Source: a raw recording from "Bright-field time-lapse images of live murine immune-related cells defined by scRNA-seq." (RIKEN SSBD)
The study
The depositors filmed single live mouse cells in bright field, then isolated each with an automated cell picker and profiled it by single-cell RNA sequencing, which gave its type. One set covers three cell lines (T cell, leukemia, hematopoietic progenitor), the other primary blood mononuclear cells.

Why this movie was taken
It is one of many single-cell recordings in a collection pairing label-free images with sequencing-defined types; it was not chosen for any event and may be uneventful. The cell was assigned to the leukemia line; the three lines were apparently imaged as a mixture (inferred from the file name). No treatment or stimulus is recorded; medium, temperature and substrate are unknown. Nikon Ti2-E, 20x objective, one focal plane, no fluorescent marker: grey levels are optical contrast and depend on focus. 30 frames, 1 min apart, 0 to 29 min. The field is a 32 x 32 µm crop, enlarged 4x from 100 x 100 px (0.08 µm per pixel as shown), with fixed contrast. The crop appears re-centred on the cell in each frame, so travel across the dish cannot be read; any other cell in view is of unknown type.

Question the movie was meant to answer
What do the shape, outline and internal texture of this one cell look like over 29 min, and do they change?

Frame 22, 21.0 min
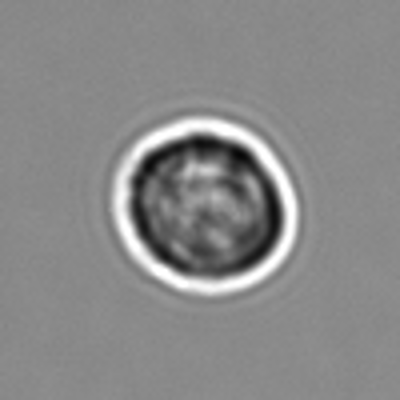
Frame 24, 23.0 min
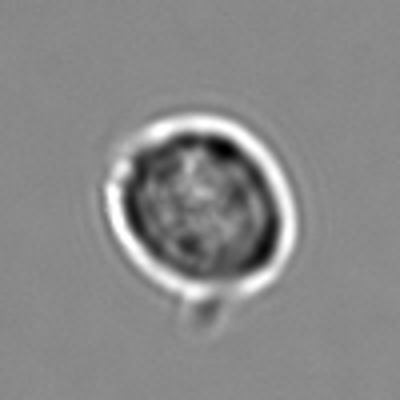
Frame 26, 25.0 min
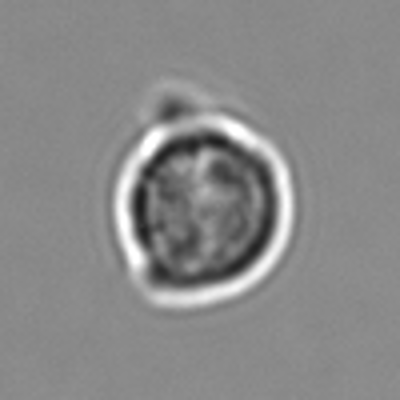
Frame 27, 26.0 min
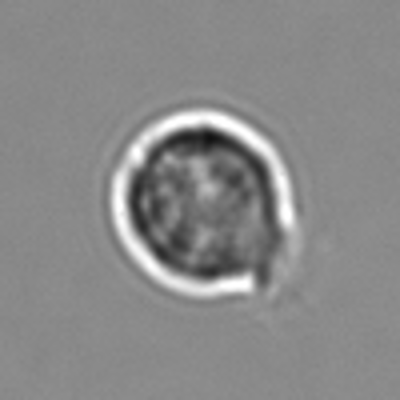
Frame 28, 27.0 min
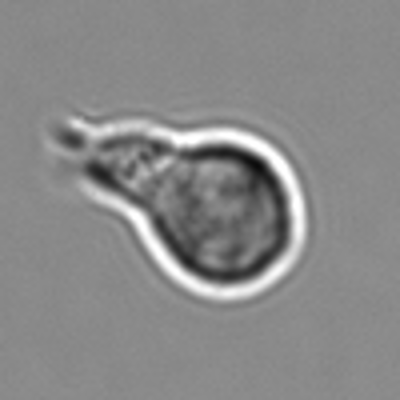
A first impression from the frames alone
Late outgrowths alternate between nearly opposite poles of the cell. Seen: from 22 to 27 min the main disturbed site is the process/knob (22-23 min), then the cap (25 min), the wide rim gap (26 min) and the long process (27 min). Judged by eye, each lies about 155-165° from the one before. At 23 and 26 min a second, weaker rim defect is already present far round the edge. At 26 min this weaker site, not the larger gap, lies where the 27 min process stands. At 12 min a faint disturbance outside the rim is also roughly opposite the speckled break. The notes described individual steps as nearly opposite but not as a run. Established: non-adherent cells with a contractile cortex can show pole-to-pole cortical oscillations, with cytoplasm pushed from side to side. Inference: two competing weak poles share one pool of pressure, so closing one favours opening the other, and the 27-29 min transfer of contents is a large swing of this oscillation. Caution: only three steps, chosen after looking; including the small peaks at 9-15 min weakens the pattern; one frame a minute may alias a faster oscillation.

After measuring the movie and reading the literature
Three opposite-side outgrowths; steady alternation not shown
A rounded mouse leukemia cell put out outgrowths three times in a row on nearly opposite sides, but only 3 of its 8 moves to a new site were that large, and two other lively leukemia cells show no such excess, so a pole-to-pole oscillation is not established.

What is missing comes first. The tests that would decide this, imaging every few seconds with membrane, actin and myosin labels, cannot be run on these data, and my own test has little power (0.28-0.43) to detect a bout of only three or four steps. The cause is therefore untested.

This leukemia cell is mostly round, and every few minutes its edge gives way and an outgrowth appears. The first reader saw late outgrowths jumping to the opposite side and proposed two weak poles sharing one pool of pressure.

The jumps are there, three of three. The main site lies at 265-285 degrees at 22-23 min, 105 at 25 min, 315 at 26 min and 160 at 27 min: steps of 180, 150 and 155 degrees (images).

As a rule for the cell, the evidence is weak and depends on what counts as an outgrowth. With moderate rim-break thresholds, 3 of 8 moves to a new site are 145 degrees or more, as chance gives (p about 0.33). Keeping only the deepest breaks, 4 of 6 are, with p of 0.03-0.05. That favours the reader, as do four positive-leaning correlations at 180 degrees, one with p = 0.007. But none is corrected for several thresholds or for a pattern picked from this same movie. In the two other protrusive leukemia cells only 2 of 12 and 2 of 12 moves are opposite, with no excess at any threshold. Alternation throughout the movie would have been detected. What is firm is that a site tends to stay put for a minute.

Imaging could contribute. The crop is re-centred, there is one focal plane and one frame a minute, so a rolling cell, or an outgrowth passing out of plane, could appear to switch sides. The 23- and 25-min knobs are blurred, and the interior stops matching at zero rotation between 24 and 25 min, though that match is ambiguous. The faint 26-min mark that seems to foretell the next process lies where the rim is dim anyway, here and in other movies. A faster oscillation could be aliased.

The best reading is short-lived bleb- or pseudopod-like outgrowths in a cell without stable polarity (about 70%, inferred). The nearest paper opened describes drug-treated T cells blebbing with low directional persistence (PMC2808253); cortical oscillation itself is established, but its key paper could not be opened. The record says nothing about outgrowths. What would be new is one unconfirmed three-step run in one cell.

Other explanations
(1) Pole-to-pole oscillation with two competing weak poles (first reader). For: the run of three, the strict-threshold result and the correlations above; such oscillations are established elsewhere. Against: moderate thresholds, 0 of 2 similar cells, the run ends at 27 min; alternation lasting the whole movie would have been detected (power 1.00). The needed tests (2-5 s imaging, membrane/actin/myosin labels) cannot be run, and aliasing at 1 frame/min is open. About 12%.
(2) Rolling, or an out-of-plane outgrowth coming into profile on the other side. For: the 23- and 25-min knobs are blurred with none in profile at 24 min; interior match at zero rotation falls from 0.61 (23-24 min) to 0.32 (24-25 min), best match 96 deg (0.50) or -90 deg (0.49). Against: ambiguous match, unrelated-cell null reaches 0.39 at 95%, and refocus or moving contents would do the same. Could explain one step of three. About 12%.
(3) Optical artefact for the whole pattern: about 3%; likely only for the weak 26-min mark.

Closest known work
Nearest opened: PMC2808253 (passages): nocodazole-treated T cells lose stable uropod and front and move by blebbing with low persistence; it cites Bornens 1989 (periodic cortical oscillation in lymphoblasts without microtubules) and Paluch 2005. Same: lymphoid-type cells, blebbing, unstable direction. Differs: drug-treated; no site-to-site angle analysis in the passages read. What would be left as new is only a three-step opposite-site run in one untreated cell, not established as a pattern.
PMC9337749 (opened, passages): review; blebbing cells can polarise in random directions without cues.
PMC9763939 (opened, passages): leukemic and lymphoma B cells under agarose, polarity defects; no alternation in passages read.
PMC1366569 (Paluch 2005, shape oscillations after cortical breakage): tried, not in the open collection; title only, so the closest mechanism was not compared in detail.
PMC5532237, PMC4328143 (abstracts only): bleb-site choice from geometry; cortical contractility fluctuations.

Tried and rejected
(a) My frame-level shuffle (p 0.66-0.98) is set aside as main evidence: it mixes within-episode persistence into the observed steps and so is biased against alternation. It was replaced by an episode-level null, which is less favourable to my reading. (b) The single-threshold result (mean 114 deg, p 0.67) is not robust: mean 140 deg, p 0.043 at threshold 0.4. (c) Furthest-radius direction picks harmless bulges in round frames. (d) Radius 180-deg correlations are significant in plate14_37 (p 0.000) and plate3_44 (p 0.006, 0.001); elongation alone does this, and rim loss shows none there (p 0.09-0.87). (e) Interior texture as rotation tracker recovers an imposed 40-deg turn but is ambiguous at 24-25 min. (f) A standing weak spot at 150 deg foretelling the 27-min process: the dip there is as large in frames 1-12 (0.14) and in other movies (0.15-0.16) as in frames 15-27 (0.16). (g) Same-frame opposite breaks: autocorrelation 0.02 at 180 deg.

